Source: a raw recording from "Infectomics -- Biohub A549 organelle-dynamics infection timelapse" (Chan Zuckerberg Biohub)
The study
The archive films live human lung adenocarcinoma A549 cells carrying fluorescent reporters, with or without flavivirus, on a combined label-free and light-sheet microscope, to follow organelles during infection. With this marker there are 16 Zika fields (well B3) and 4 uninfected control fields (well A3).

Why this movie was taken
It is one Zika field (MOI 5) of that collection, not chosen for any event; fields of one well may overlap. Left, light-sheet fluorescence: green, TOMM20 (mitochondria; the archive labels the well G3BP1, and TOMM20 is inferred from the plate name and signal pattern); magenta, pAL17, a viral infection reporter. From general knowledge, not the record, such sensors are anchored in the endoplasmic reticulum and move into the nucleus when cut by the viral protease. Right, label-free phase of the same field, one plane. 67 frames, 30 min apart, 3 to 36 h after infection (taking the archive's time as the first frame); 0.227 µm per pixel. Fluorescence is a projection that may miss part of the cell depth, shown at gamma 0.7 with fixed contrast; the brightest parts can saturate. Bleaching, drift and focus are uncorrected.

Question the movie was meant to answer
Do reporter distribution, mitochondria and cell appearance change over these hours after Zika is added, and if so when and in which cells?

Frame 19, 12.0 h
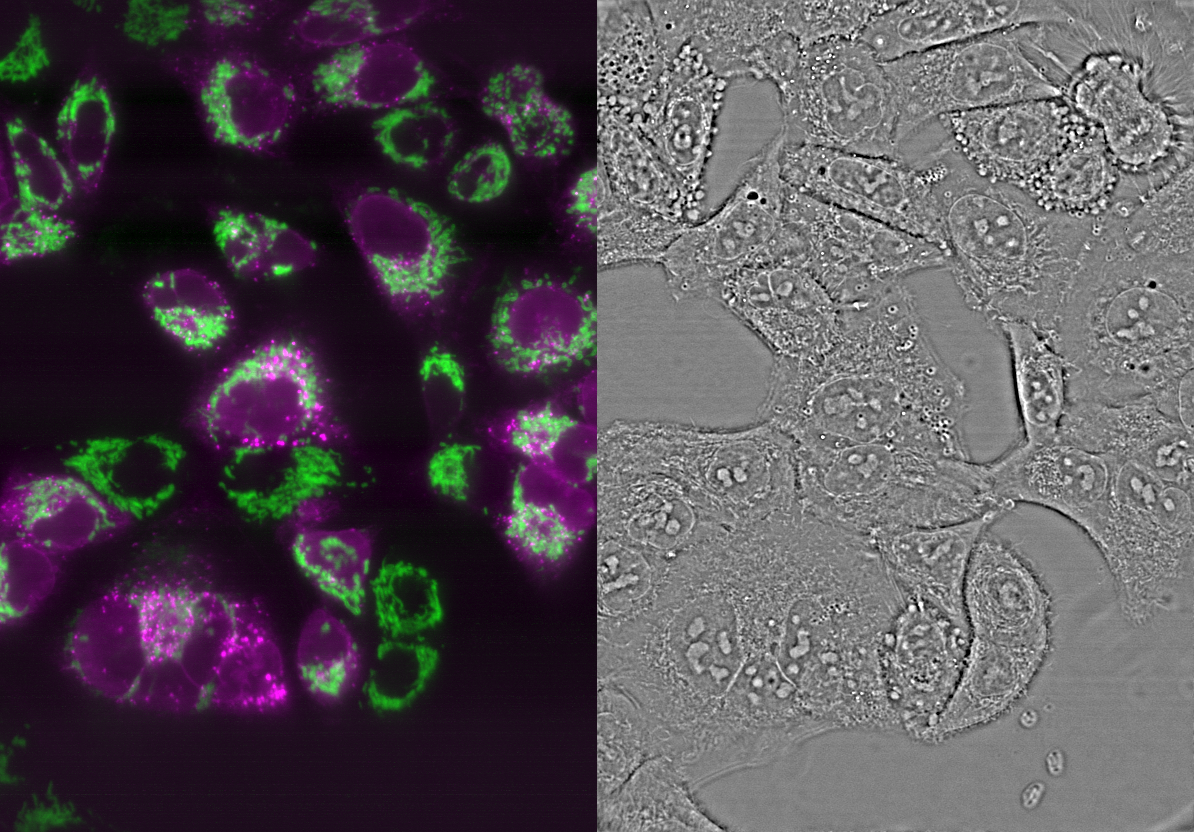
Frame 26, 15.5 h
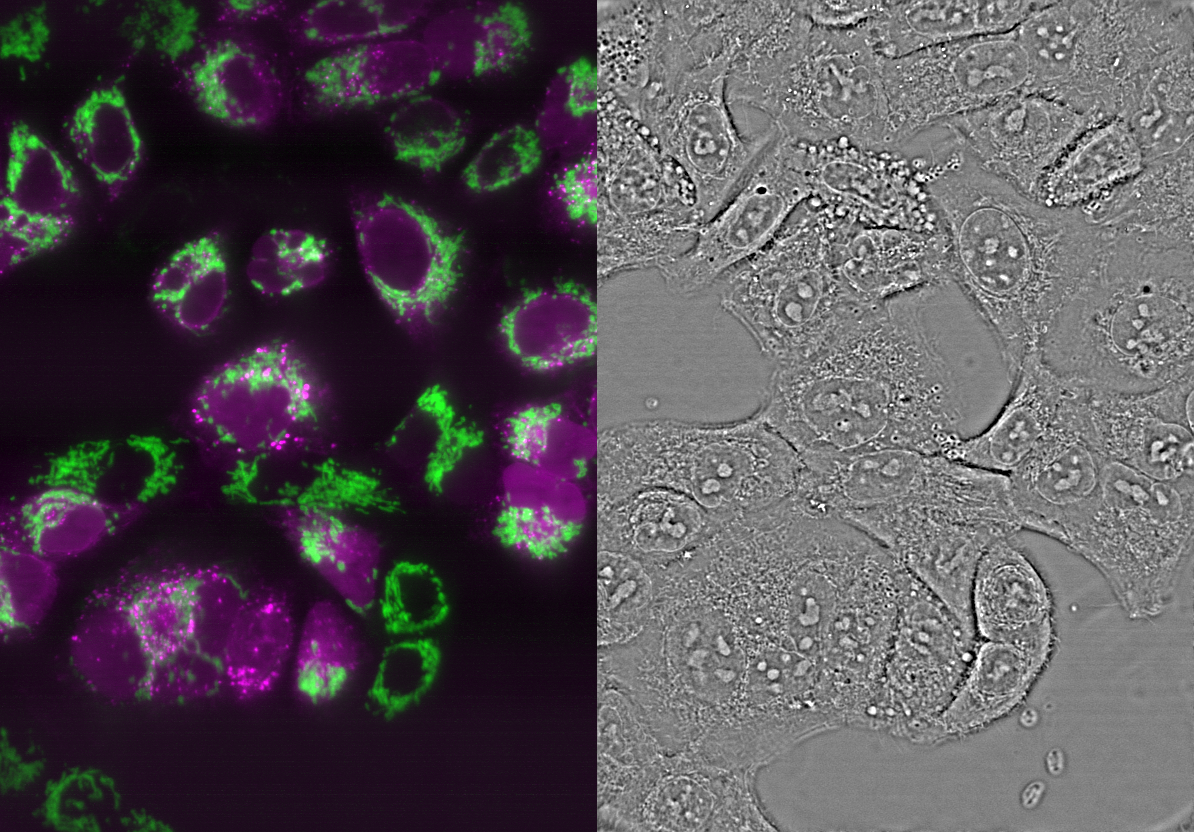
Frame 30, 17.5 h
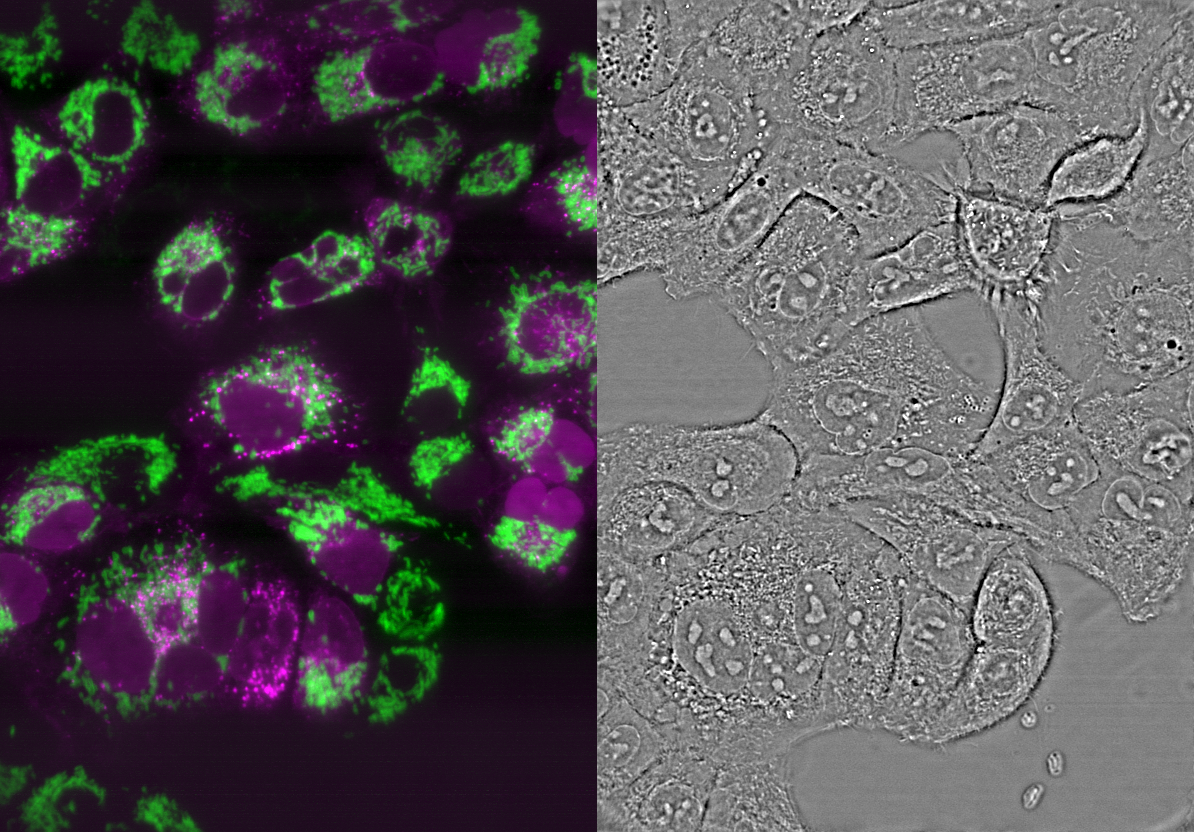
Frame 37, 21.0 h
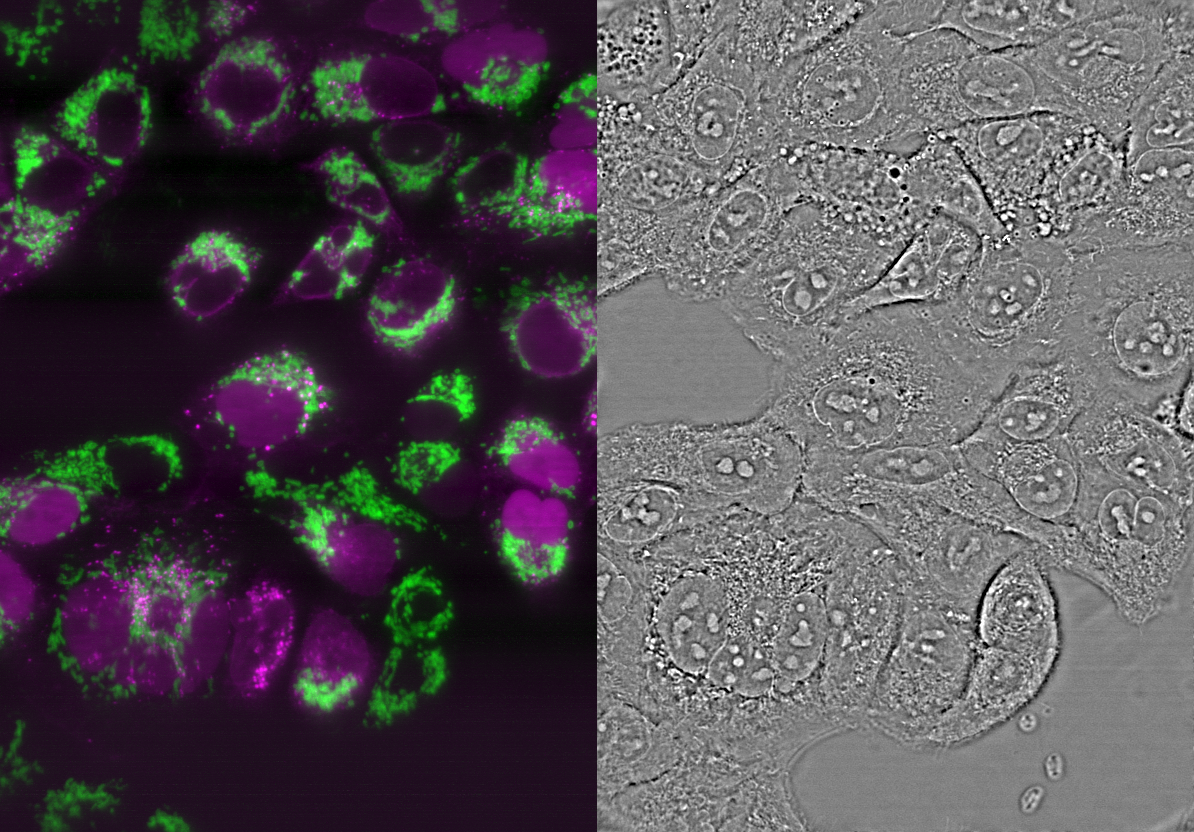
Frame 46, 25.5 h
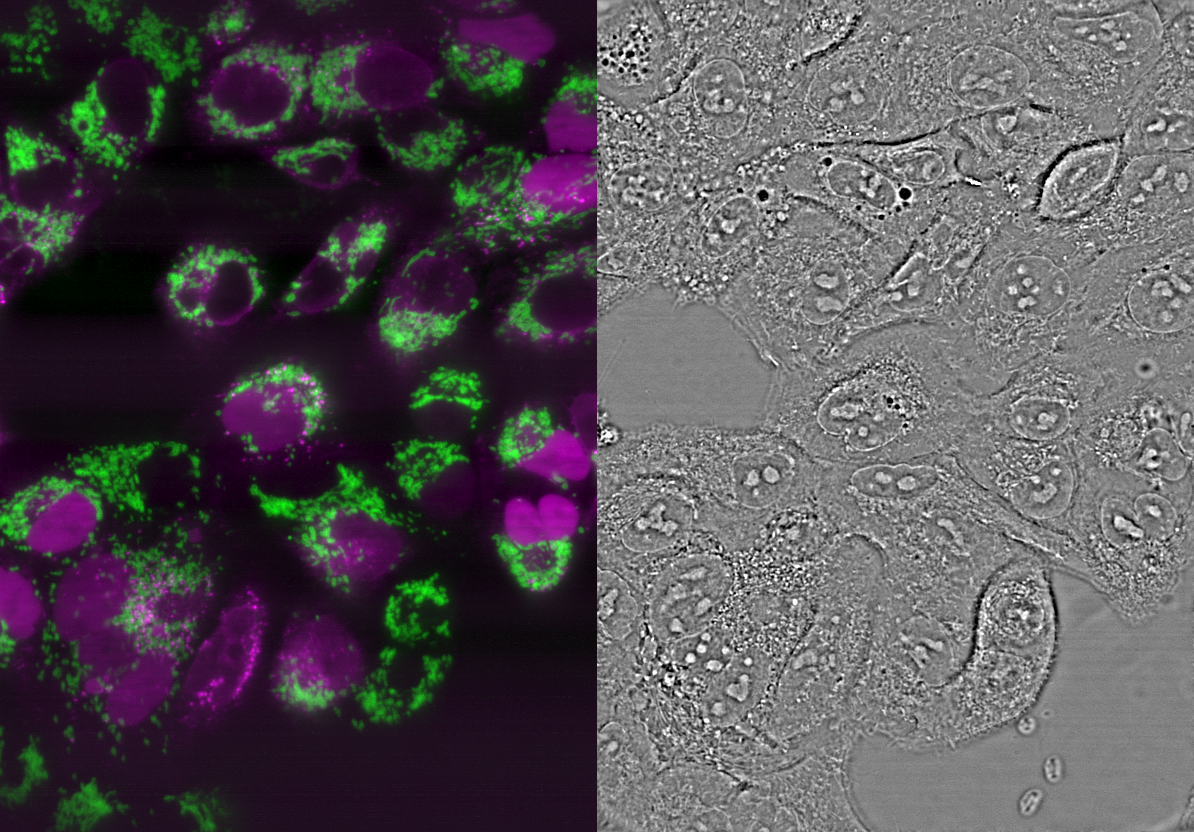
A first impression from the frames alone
Sisters switch on nuclear pAL17 nearly in step about ten hours after birth. Seen: both nuclei are level until about 17.5 h, then brighten together by 19.5 h, while neighbours of similar brightness do not. Inference: if the timing of protease onset is set by how much viral RNA or how many replication sites the mother carried, sisters would inherit the clock. Shared reporter level or shared innate immune state are alternatives. The right-edge and top-right pairs also rise as pairs, although less tightly in time.

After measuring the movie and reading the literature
Sister cells' viral sensor: often together, not always
Two newborn sister cells lit up a Zika infection sensor in their nuclei within half an hour of each other, but so did unrelated cells in the same dish, and one of nine sister pairs split, with one sister on and the other still off about 13 hours later.

The test that the inherited-clock idea needs came out against it in the main movie: sisters start no closer in time than non-sisters of the same field (0.50 against 0.42 h, three pairs, 12 non-sister comparisons). Viral RNA, which would test the mechanism, was not imaged.

The observation itself is largely there. A cell at the left edge divides at 7.5 h. Both daughters' nuclei stay level until about 18 h, then gain reporter side by side to 1.35 and 1.42 times by 20.5-22 h and keep climbing to 31 h. Uninfected fields show no sustained rise. Magenta in every movie, controls included, peaks at 19.5-20 h and drops; this pulse is a few per cent, too small to make the rise but able to sharpen its edge.

I measured nine sister pairs in four fields of one well. Six of nine start within one frame by a 1.3-fold criterion, but 13 of all 18 nuclei start at 18.5-20 h, across unrelated families. Stricter criteria separate several of those pairs by 3-5 h. Co-timing at 19 h is therefore what a fairly synchronous infection would give by itself.

One of nine pairs splits. In field 001003 a cell divides by 6.5-7 h into daughters of near-equal reporter. One nucleus rises from about 19-19.5 h to 30 units; the other, followed by its nucleoli, is at 11 when tracking ends at 32.5 h. It was not followed later.

Some measurements favour kinship. With pair B included (both sisters low), pooled onset is closer in sisters (p=0.03), and within fields so are the fold to 25-27 h and the level at 24-26 h (p=0.05 and 0.04). Without B, none of the within-field onset tests shows an advantage, while level at 17-18 h does (p=0.025). Sisters thus resemble each other in brightness mostly before the rise, so shared reporter level may explain shared amplitude. Shared virus or immune state is not excluded. These tests are many, uncorrected and on hand-picked pairs.

An A549 Zika reporter timed translocation cell by cell (PMC5850402), and A549 sisters share death modes under a toxin (PMC6039982). What is left as new is the sister comparison, chiefly one split pair. The projection and 30-min sampling could shift an onset by a frame, but not readily produce a nearly threefold difference between adjacent sisters. Staining viral RNA in sisters soon after division would test the cause.

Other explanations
1) Inherited viral load or replication sites set onset (about 20% as a real contribution). For: the tests with B listed above; L and R, born half an hour apart, differ between pairs by 1.5-3 h on 1.4x. Against: no within-field advantage without B; half-rise mean 3.7 h in sisters against 4.0 h pooled, p=0.34; P3, near-equal total just after division (16.5 against 19.2 in a fixed disc), then a 2.5-2.9-fold nuclear ratio. Unequal partition could explain P3. Needs viral RNA; cannot be run here.

2) Shared reporter level or import capacity (about 40% for shared amplitude, not exclusive). For: L2/L1 constant; sister levels similar at 17-18 h. Against it setting onset: P3.

3) Focus or illumination artefact alone (about 5%): about 4% at control sites against 35-42% in L.

4) Shared innate immune state (about 10%): not testable here.

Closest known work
Nearest opened: PMC5850402 (passages read), an A549 Zika NS4B-NS5 NLS-GFP reporter. Same reporter principle and cell line; translocation first seen at 9.5 h at MOI 10, per-cell timing linked to death, none in mock. The passages read give no sister comparison.

PMC6039982 (passages read): A549 sisters tend to die by similar modes under yessotoxin. Same cell line and sister correlation; no virus.

PMC6418128 (abstract only): sister mouse stem cells have correlated, often synchronous transcription; no infection.

PMC8100109 (abstract only): single-cell poliovirus kinetics; no sister comparison in the abstract.

Left as new: sister-pair comparison of flavivirus-reporter onset, including one split pair. Search covers titles and abstracts only, so absence is weak evidence.

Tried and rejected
Tests not runnable: viral RNA in sisters; non-sisters matched for distance and reporter level (too few); independent wells.

Pure illumination artefact: rejected by control means and sites. Onset depends on definition: differences per pair on 1.4x / half-rise (corrected) are L 0/0.5, R 1.5/3, T 4/4, P1 5/4.5, P2 3/1.5, Q1 1/0, Q2 4/2 h. P1 therefore counts as split by 4-5 h on these but only 0.5 h on 1.3x, so I no longer call it discordant. A breakpoint fit was unstable.

Pair B has mitochondria over the nuclei and was left out of; putting it in favours sister similarity, so both versions are given. Cell E was not used: its nucleus is outside the frame before about 17.5 h. The late-dividing pair near (420,250) was only viewed. Pairs were hand-picked, and many tests were run without correction.

Raw-data limits: the projection may miss cell depth and includes signal above or below the nucleus; gamma was inverted but 8-bit reduction, saturation of bright puncta, focus shifts and the 19-20 h pulse remain. These could shift an onset by a frame or more. They are unlikely to make P3: its values are stable for radii of 5, 9 and 13 pixels, 9 against 26 at 28.5 h, side by side in the same frames.

